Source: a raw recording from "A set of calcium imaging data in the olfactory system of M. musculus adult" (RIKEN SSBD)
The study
In vivo two-photon calcium imaging at several levels of the adult mouse olfactory system, comparing activity during nasal airflow (natural breathing, artificial sniffing or continuous flow) and during odors at several dilutions.

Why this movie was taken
It is one trial of a concentration series with 'Hex' (hexanoic acid or hexanal), butyric acid and no-odor blanks, made to compare odors and dilutions. Here it is Hex 1:900 (read from the file label) in a living, tracheotomized mouse, with artificial sniffing at one cycle per 0.6 s (inferred). GCaMP3 reports calcium in mitral/tufted cells, probably their dendrites in glomeruli. Both panels show the same 509 x 24 µm strip, 0.66 µm per pixel. Top: fluorescence, gray. Bottom: dF/F against the mean of 48-53 s; black no change, red +30%, yellow +80%, white +150% or more, blue -25%, cyan -50%. There are 207 frames, 0.106 s apart, each the mean of 3 scans, covering 48.0-69.8 s of a 73 s recording. Odor onset was not recorded; about 55 s is an estimate from sampled trials of the series, and the offset is unknown. No motion or bleaching correction; detector offset not subtracted.

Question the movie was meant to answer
Does mitral/tufted calcium change around this odor presentation, and if so where, when and in which direction?

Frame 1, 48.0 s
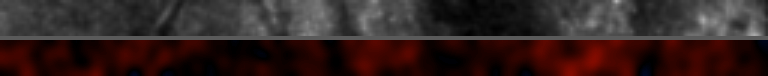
Mitral and tufted cells are the olfactory bulb's output neurons, and this strip probably crosses their apical tufts in several glomeruli, where axons of sensory neurons sharing one odorant receptor converge. GCaMP3-bright, finely mottled patches fit dendritic neuropil. The dark gap between the brighter patches could be a vessel or tissue with little indicator, and the thin oblique dark line is probably a capillary.

In other work, sensory axons release glutamate onto these tufts, and the resulting depolarization and spiking raise dendritic calcium. Periglomerular and granule cells oppose this with inhibition, so an odor can push calcium up or down. Sensory neurons can also respond to airflow itself, so artificial sniffing may drive the bulb rhythmically without odor. The trial asks what hexanoic acid or hexanal at 1:900 adds to that background.

The cells are probably still in their pre-odor state, about 7 s before the estimated onset. Calcium signal sits modestly above the 48–53 s mean in several patches, the strongest just beyond the dark gap, but stays below about +30%. That patchiness could reflect one phase of sniff-locked activity, with glomeruli differing in airflow drive. Spontaneous activity, slow drift or bleaching could also explain it, and one frame cannot separate them.

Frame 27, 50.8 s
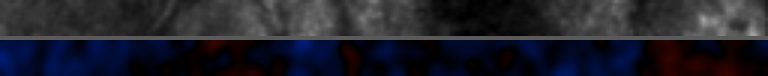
The mitral/tufted tufts already follow a regular rhythm without odor, with no lasting change. Calcium rises and falls in most patches about every 0.6 s, the assumed sniff interval, cresting near 48.5, 49.2, 49.8 and 50.3 s. Averaged over a patch, the swings stay within about 12% either way and return to the same level. This argues against bleaching or one-way drift as the main cause of the high signal at 48.0 s.

The patches do not swing entirely together. The far-end tufts crest first, about 0.1 s before the patches on either side of the dark gap, so they are already raised at 49.1 and 50.8 s when most others are low. In other work, sensory input locks to nasal airflow even without odor, and its peak time differs among glomeruli (PMC7378796). Airflow-driven input, shaped by local inhibition, could produce such offsets; movement with ventilation would share the period but would not easily give neighbouring patches different phases. Any odor effect must outlast or exceed these swings.

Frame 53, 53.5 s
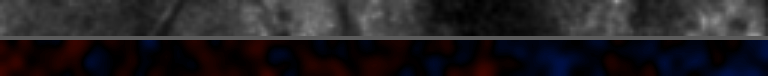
The mitral/tufted tufts keep time with the assumed sniff before the estimated odor onset. Calcium crests again in most patches near 51.0, 51.6, 52.1, 52.8 and 53.4 s, each 0.5-0.7 s after the last, and this one rhythm accounts for most of the fluctuation in the brighter patches. The swings stay small, within about 10-11% of the mean on average over a patch; the near-end tufts reach about +9% at 52.2 s, their largest crest so far.

The far-end tufts keep leading, cresting at 50.9, 51.5, 52.0, 52.7 and 53.3 s, about 0.1 s before the patches around the dark gap and slightly more before the near-end tufts. So steady an order strengthens the idea that glomeruli receive airflow-driven input at different phases. The tissue shifts sideways by less than 0.1 µm, so sideways movement cannot account for the swings, though a small focus change with ventilation remains possible. Nothing here outlasts or exceeds the background swings, so no odor effect is evident yet.

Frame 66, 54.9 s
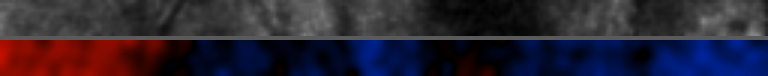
The mitral/tufted tufts at the near end, up to the oblique capillary, abruptly raise their calcium, probably the first sign of an odor response. Their signal is near the mean at 54.8 s and about 17% above it by 54.9 s, locally 20-30%, across a stretch a little over 100 µm long. That is the scale of one or two glomeruli (median diameter about 78 µm; PMC12686850). A fast rise that fills the neuropil this evenly fits sensory axons exciting many tufts together. The timing matches the estimated onset. The rise is already about twice their largest earlier crest and comes where their sniff cycle should be near its trough, but it must persist or grow to count.

The other patches complete two more ordinary sniff cycles, cresting near 54.0 and 54.5 s; the second patch, on the near side of the dark gap, reaches about +13% at 54.0 s. They then fall 3-11% below the mean by 54.9 s. Lateral inhibition could contribute, but troughs of about this size occurred earlier, so the sniff rhythm is enough to explain them.

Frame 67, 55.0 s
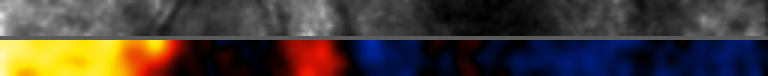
The near-end mitral/tufted tufts are now strongly excited. Their calcium signal climbs from about 17% above the pre-odor mean to roughly 80% on average, locally 100%, in a tenth of a second, well beyond every earlier swing. The rise at 54.9 s was therefore the start of a real response, most likely to the odor, since it comes close to the estimated onset. Sensory axons carrying a matching receptor probably released glutamate onto many tufts nearly together, and the resulting depolarization and spiking let calcium in.

The response stops sharply around the oblique capillary, as expected if a glomerular border confines the input. A second patch, about 40 µm wide and on the near side of the dark gap, goes from slightly below the mean to about 20-25% above it, higher in its core, starting one frame later. Weaker or later sensory input could explain that lag. The tissue between them stays near the mean and the far patches 6-9% below, so a general brightening or focus change is unlikely. Those small decreases still fit a sniff trough and do not establish inhibition.

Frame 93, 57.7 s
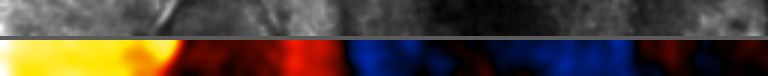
The odor-driven mitral/tufted tufts peak, then fade at different rates. The near-end tufts exceed +150% from 55.2 s and, from about 56 s, pulse every 0.5-0.6 s as each sniff re-excites them; their troughs sink to about +85% by 57.7 s. The second patch peaks near +130% at 55.4 s, so its later start did not mean weak input. It falls to about +60% by 56.4 s and +25% by 57.7 s. Faster receptor-neuron adaptation or stronger local inhibition there could explain this; GCaMP3's slow decay also prolongs both signals. The tissue between gains a weak, lasting signal of 5-20%.

Beside the second patch and before the far-end patch, calcium drops to about 10% below the mean and stays there. Their sniff swings shrink too, nearly vanishing beside the second patch. Bleaching would not flatten the rhythm, so these tufts have probably lost airflow-driven excitation or are inhibited. In other work, suppressed tufts usually also receive less glutamate, with little evidence for lateral inhibition (PMC8059884).

The far-end tufts largely miss one upswing, staying 6-12% low until 55.4 s, then pulse higher each sniff, to about +23% at 57.4 s, twice any pre-odor crest. Some of that growth also occurs in a no-odor trial of this series, so the early pause is more likely to come from odor than the later growth.

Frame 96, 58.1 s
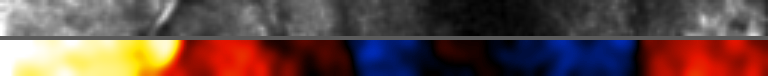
The near-end mitral/tufted tufts are excited again before the previous pulse has decayed, so their input has not ended. Their calcium turns up from about +85% just after 57.7 s and reaches roughly +130% by 58.1 s, highest at the strip's end. A step this fast and brief, about 0.6 s after the crest at 57.4 s, fits a fresh sniff driving sensory axons, with GCaMP3's slow decay carrying signal over from earlier sniffs; whether odor is still flowing is unknown.

The tissue past the capillary and the far-end patch rise alongside, each to about +25%, while the second patch falls from about +25% to +7%. The in-between rise is centered away from both strong responders and comes as the second patch fades, so modest input of its own looks likelier than out-of-focus light. The far-end crest is again about twice its pre-odor size, so these tufts now follow each sniff more strongly than before.

The depressed regions hold about 10-13% below the mean and barely join this upswing, as expected if their airflow drive is weakened or opposed by inhibition.

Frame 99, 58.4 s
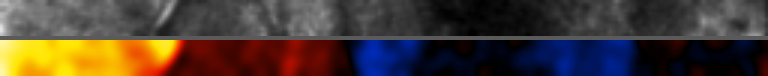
The near-end mitral/tufted tufts lose calcium again right after their latest upswing, as expected if each sniff gives them a short burst of input. Their signal slides from about +120-130% to roughly +70% in 0.3 s, and is lowest just before the capillary. It is still well above the pre-odor mean, so the odor response continues, carried partly by GCaMP3's slow decay.

The tissue past the capillary falls alongside, from about +25% to +11%, and the far-end patch drops from about +23% to its mean. That rise and fall together fits a shared airflow phase. The far-end tufts made equally quick, smaller falls before odor, and their troughs now end near the mean instead of about 10% below it, so their whole cycle sits higher.

The second patch does the opposite, edging up from about +7% to +15% as the others fall, which suggests weak input at a different point in the sniff. The depressed regions hold about 11-13% below the mean with little of their former rhythm, which fits lost drive or lasting inhibition better than bleaching.

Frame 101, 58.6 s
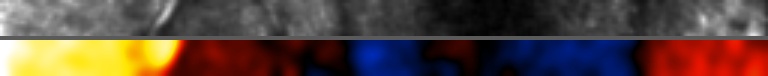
The near-end mitral/tufted tufts receive another burst of input. Their calcium turns upward from about +70% to roughly +110% within 0.2 s, and goes higher at the strip's very end. This rise starts about 0.6 s after the one that began just after 57.7 s, one assumed sniff cycle, which strengthens the view that each sniff briefly re-excites their sensory axons on top of slowly decaying GCaMP3 signal.

The far-end tufts rise in step, from their mean to about +23%, again twice their pre-odor crests. They follow the same airflow rhythm more strongly than before odor. Because similar growth appears in a no-odor trial of this series, it could come from the switch in airflow as much as from the odor itself. Their texture stays in place, so a sideways shift is unlikely.

The tissue past the capillary joins only weakly, from about +8% to +12%, so its input may be fading. The second patch, out of step, drifts from about +8% to +4%, and the depressed regions stay about 10-13% low.

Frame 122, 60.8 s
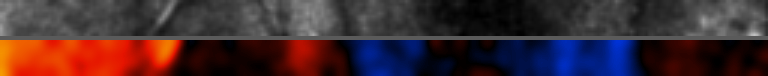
The near-end mitral/tufted tufts keep pulsing with the assumed sniff rhythm while their odor response runs down. Their calcium crests weaken from about +110% at 58.7 s through +87% and +82% to +70% at 60.5 s, and the troughs sink from +60% at 59.0 s to +38% at 60.8 s. Receptor-neuron adaptation, local inhibition or falling odor concentration could each weaken successive bursts. These crests now coincide with the far end's, whereas before odor they trailed by about 0.14 s. Strong input may make these tufts fire earlier in the sniff; in other work, mitral cells advance their phase when excited by odor (PMC7378796).

The far-end tufts cycle between about +4% and crests that grow slightly to +30%, well above their pre-odor range. Growing crests argue against a simple fall in odor supply as the only cause of the near-end run-down.

The second patch runs regularly out of step. It crests at about +10-15% near 58.9, 59.4, 60.1 and 60.8 s, when the near-end and far-end tufts are low, so it still receives weak input at a later phase. The depressed regions stay 6-15% below the mean with weakened rhythm, while the far-end tufts do not sink, which argues against uniform bleaching.

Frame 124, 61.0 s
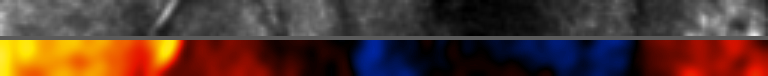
The near-end mitral/tufted tufts receive another, weaker burst of input. Their calcium climbs from about +38% to +60% in 0.2 s, locally higher at the strip's end and against the capillary. The upturn begins about 2.4 s after the one near 58.4 s, four assumed sniff cycles, which further supports sniff-timed drive by sensory axons. The crest is below the +70% at 60.5 s, so the run-down continues at about 10% per sniff.

The far-end tufts rise in step, from about +4% to +19%, short of their +28% crest one sniff earlier. The tissue past the capillary joins with about +15%, so its input has not ended.

The second patch instead falls from about +15% to +4%, again opposite to the near-end and far-end tufts, which supports input at a different sniff phase.

The depressed regions stay about 8-9% below the mean, slightly shallower before the far-end patch, where a small sniff swing survives.

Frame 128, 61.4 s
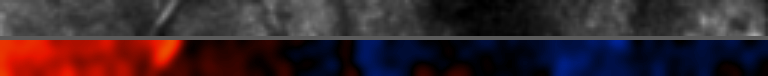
The near-end mitral/tufted tufts slide down after their latest burst, and this time go clearly deeper than before. Their calcium falls steadily from about +60% to +25% in 0.4 s, below the +38% trough one sniff earlier. GCaMP3 decay after a brief, sniff-driven input would look like this; a longer wait is needed to tell whether the next burst comes.

The far-end tufts fall in step, from about +19% to 4% below the mean, lower than any trough since about 56.6 s. The tissue past the capillary also declines, from about +15% to +5%. The second patch sinks from about +4% to slightly below its mean and does not show the crest expected in this phase.

The depressed regions make their largest upswing since odor onset, reaching only about 1-2% below the mean at 61.1-61.2 s before dipping again to 6-8% below. Airflow drive may be starting to return to them, or inhibition to ease.

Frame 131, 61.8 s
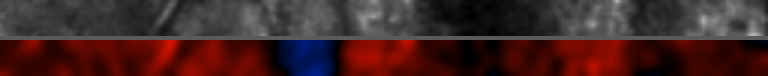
The near-end mitral/tufted tufts appear to lose their odor drive: instead of a burst cresting around 61.6 s, their calcium keeps falling, from about +25% to +9%. The far-end tufts still crest, at about +10% near 61.6-61.7 s, before falling again, so airflow input continues. Odor offset is the simplest explanation, although one missed burst does not prove it.

The rest of the pattern inverts. Both depressed regions swing through their mean to about +17% by 61.8 s, beyond their usual pre-odor crests, while the second patch drops to about 9% below it. The depressed tufts may be regaining airflow-driven excitation, or escaping inhibition with some rebound; lingering local inhibition or adapted sensory input could explain the second patch's dip. This reversal makes bleaching unlikely as the cause of the earlier depression.

The tissue past the capillary jumps to nearly +20% as the near-end tufts fall, so its input seems separate. The fine texture stays in place and about as sharp through the reversal, so a focus shift is not the likely cause.

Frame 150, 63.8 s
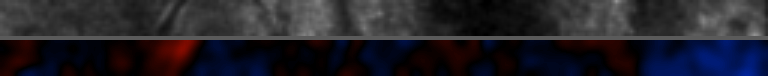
The near-end mitral/tufted tufts have lost their odor response. Their calcium settles near the pre-odor mean by 62.1 s and then makes only small sniff-sized crests, +4% at 62.9 s and +6% at 63.6 s, while the far-end tufts keep swinging between about +6% and -9%. Continued airflow drive without large bursts favors odor offset between about 61.0 and 61.6 s over one missed burst, though complete adaptation remains possible.

The aftermath lasts longer. The second patch stays about 10-15% below its mean until 62.7 s, then climbs back to it by 63.5 s; lingering local inhibition, an afterhyperpolarization or reduced sensory input could explain this. The formerly depressed regions regain full sniff swings set above their pre-odor level, cresting at about +18% and +21% before easing toward the mean by 63.8 s. This transient overshoot fits release from suppression, whether inhibition ends or withheld excitation returns.

A narrow strip along the capillary stays about 15-20% raised after the adjacent neuropil settles. It brightens at the same time in a no-odor trial of this series, and the tissue does not shift, so a small change in the vessel is likelier than calcium or movement of the whole field.

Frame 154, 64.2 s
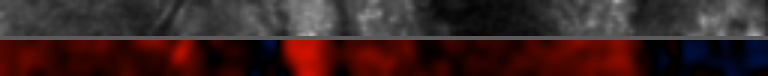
Mitral and tufted tufts across most of the strip share one more upswing of the ongoing airflow rhythm, not renewed odor drive. Their calcium sits near or slightly below the mean at 63.9 s, then rises within about 0.3 s. The near-end tufts reach about +7% and the formerly depressed regions +10-13%, close to their pre-odor crests.

The second odor-responding patch rises most, to about +19%, above any pre-odor crest, having been 10-15% below its mean until 62.7 s. Its suppression has thus turned into a rebound. Recovering excitability, easing inhibition or renewed sensory sensitivity could let the same airflow drive it harder.

The far-end tufts go first, cresting at about +3% near 64.1 s and already falling while the second patch still climbs. That again fits glomeruli with different sniff phases. The near-end tufts' small rise shows they can still be excited, which modestly favors odor offset over complete adaptation.

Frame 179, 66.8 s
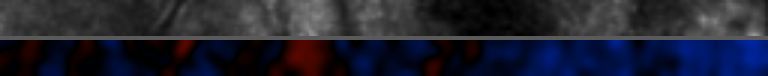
The mitral/tufted tufts keep an airflow-paced background, with no sign of renewed odor drive at the near end. Calcium crests in most patches near 64.7, 65.4, 66.0 and 66.5 s, about 0.6 s apart, and the near-end tufts stay within about -3% to +10%. This supports sniff-locked sensory input, although ventilation-linked focus changes would keep the same time.

The second patch stands out. Its crests reach +20-27%, largest at 65.4 s, and its troughs return only to about +1-6%, so it swings more widely and around a higher level than before odor. An after-effect of odor in this glomerulus, such as recovery from adaptation or reduced local inhibition, could explain the rebound. A lasting shift is unlikely, because the texture has not moved and a no-odor trial of this series shows no such rise.

The far-end tufts now crest only at about their mean, at 64.6, 65.2, 65.9 and 66.4 s, and sink to about -10 to -12% between. Their sniff swing is slightly smaller than before odor and lower overall. Weaker airflow input, residual suppression or bleaching could lower them. The formerly depressed region before them dips about 7-8% below its mean by 66.8 s, so any release from suppression was transient.

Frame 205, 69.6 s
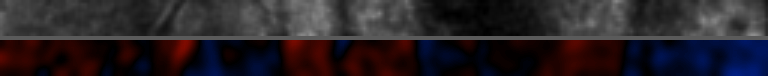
The mitral/tufted tufts remain on their sniff-paced background, with no renewed odor drive. Calcium crests near 67.1, 67.7, 68.3, 68.9 and 69.6 s in most patches outside the far end and falls low or mixed between, one cycle per assumed 0.6 s sniff. The near-end tufts swing only between about +7% and 4% below their mean, far below their odor response.

The far-end tufts crest once per sniff too, at 67.0, 67.6, 68.2, 68.8 and 69.5 s, about 0.1 s before the formerly depressed regions and slightly more before the near-end tufts and the second patch. They led in the same way before odor, so the order of airflow input across these glomeruli has outlasted the stimulus. Their crests reach only about -1% to +3% and their troughs about -11%. A steady level with a stable rhythm argues against progressive bleaching.

The second patch's rebound fades. Its crests decline from about +18% to +7-8%, and by 69.3 s it dips 5% below its pre-odor mean.

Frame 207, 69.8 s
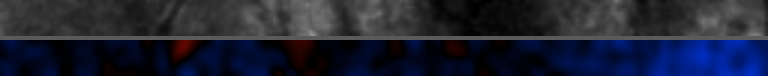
The mitral/tufted tufts fall together into another trough of the background rhythm, and the movie ends without renewed odor drive. Over 0.2 s, calcium drops from about +3-5% to 2-7% below the mean in the near-end tufts and the formerly depressed regions; the second patch falls a frame later, from about +7% to +1%. This low comes about 0.6 s after the one at 69.2-69.3 s, one assumed sniff cycle, as expected when airflow input pauses.

The far-end tufts sink from about -6% to -14%, already ahead of the others. Their cycle now lies lower than before odor, so residual suppression, bleaching or weaker airflow input remains possible. A widespread, fast fall could also include ventilation-linked focus change.

Overall, the odor probably excited the near-end tufts strongly from about 54.9 to 61.5 s and the second patch more briefly, followed there by a dip and a rebound. Neighbouring tissue dipped modestly and lost much of its sniff rhythm, then overshot. The far-end tufts largely missed one upswing and then followed each sniff more strongly until about 61 s, partly as they do without odor.

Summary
Olfactory sensory axons excite mitral/tufted tufts in glomeruli, while local interneurons can inhibit them; GCaMP3 reports the resulting dendritic calcium. Before odor (48.0-54.8 s), calcium swung every 0.6 s, by about 5-13% per patch, with the far-end tufts leading by about 0.1 s, which fits sniff-driven input. At 54.9-55.0 s the near-end tufts, up to the oblique capillary, rose to about +80%, and by 55.2 s they exceeded +150%. A second patch peaked near +130% at 55.4 s but fell to about +25% by 57.7 s. The near-end tufts pulsed with each sniff, weakening to +60% at 61.0 s. Regions beside the second patch and before the far-end patch sat about 10% below their means and lost much of their sniff rhythm. The far-end tufts largely missed one upswing, then pulsed up to +30%. Around 61.0-61.8 s the near-end pulses failed and the depressed regions overshot. The second patch dipped to -15%, then rebounded to crests of about +27% at 65.4 s. Odor offset is the likeliest cause, though unrecorded. By the end, most patches had returned to small sniff-paced swings, the far end slightly low.

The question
Largely yes. Mitral/tufted calcium changes near the estimated odor onset. It rises in the near-end tufts from 54.9 s to about 61.5 s and in the second patch mainly from 55.0 to 57.7 s (frames 54.9-57.7 s). It falls modestly in two neighbouring regions until about 61 s (55.0, 60.8 s). A no-odor trial of the same strip, identified by its file name, helps separate causes. There the near-end tufts do not respond (at most +10%), so their excitation is odor-linked. The second patch reaches only about +39%, the far-end tufts pulse to about +22%, and the region before the far end also sinks by about 10%; these changes may partly reflect airflow switching or residual odor. The dip beside the second patch does not occur without odor. Single trials without recorded odor and sniff times cannot fix onset or offset exactly. The detector offset left in the signal probably makes dF/F too small, most in dim tissue, and the display hides near-end peaks above +150%.

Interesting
1. The second patch faded within about 2 s, dipped below its mean, then rebounded, while the near-end tufts pulsed until about 61 s. Glomeruli may differ in receptor adaptation or local inhibition. In the sampled trials the near-end response lasted better at 1:8100 and ran down faster at 1:100, which fits concentration-dependent adaptation or inhibition. The difference is clear, the cause is not. Imaging sensory-axon calcium or glutamate release in the same glomeruli, with and without GABA blockers, would separate these.

2. The depressed regions lost much of their sniff swing during odor and overshot afterward. Loss of airflow-driven excitation explains this as well as lateral inhibition; in other work, suppressed tufts usually also receive less glutamate (PMC8059884). Confidence that suppression is real is moderate to high beside the second patch, where the blank shows none. Image glutamate and calcium together there, and silence periglomerular or short-axon cells.

3. The far-end tufts led by about 0.1 s before and after odor, while during odor the near-end crests moved forward to coincide with them and the second patch lagged further. Sniff phase may thus be glomerulus-specific and shifted by odor. Confidence is moderate, since slow GCaMP3 shapes crest times. Record sniff phase, separate nasal airflow from tracheal ventilation, vary sniff rate, and use continuous or blocked nasal flow.

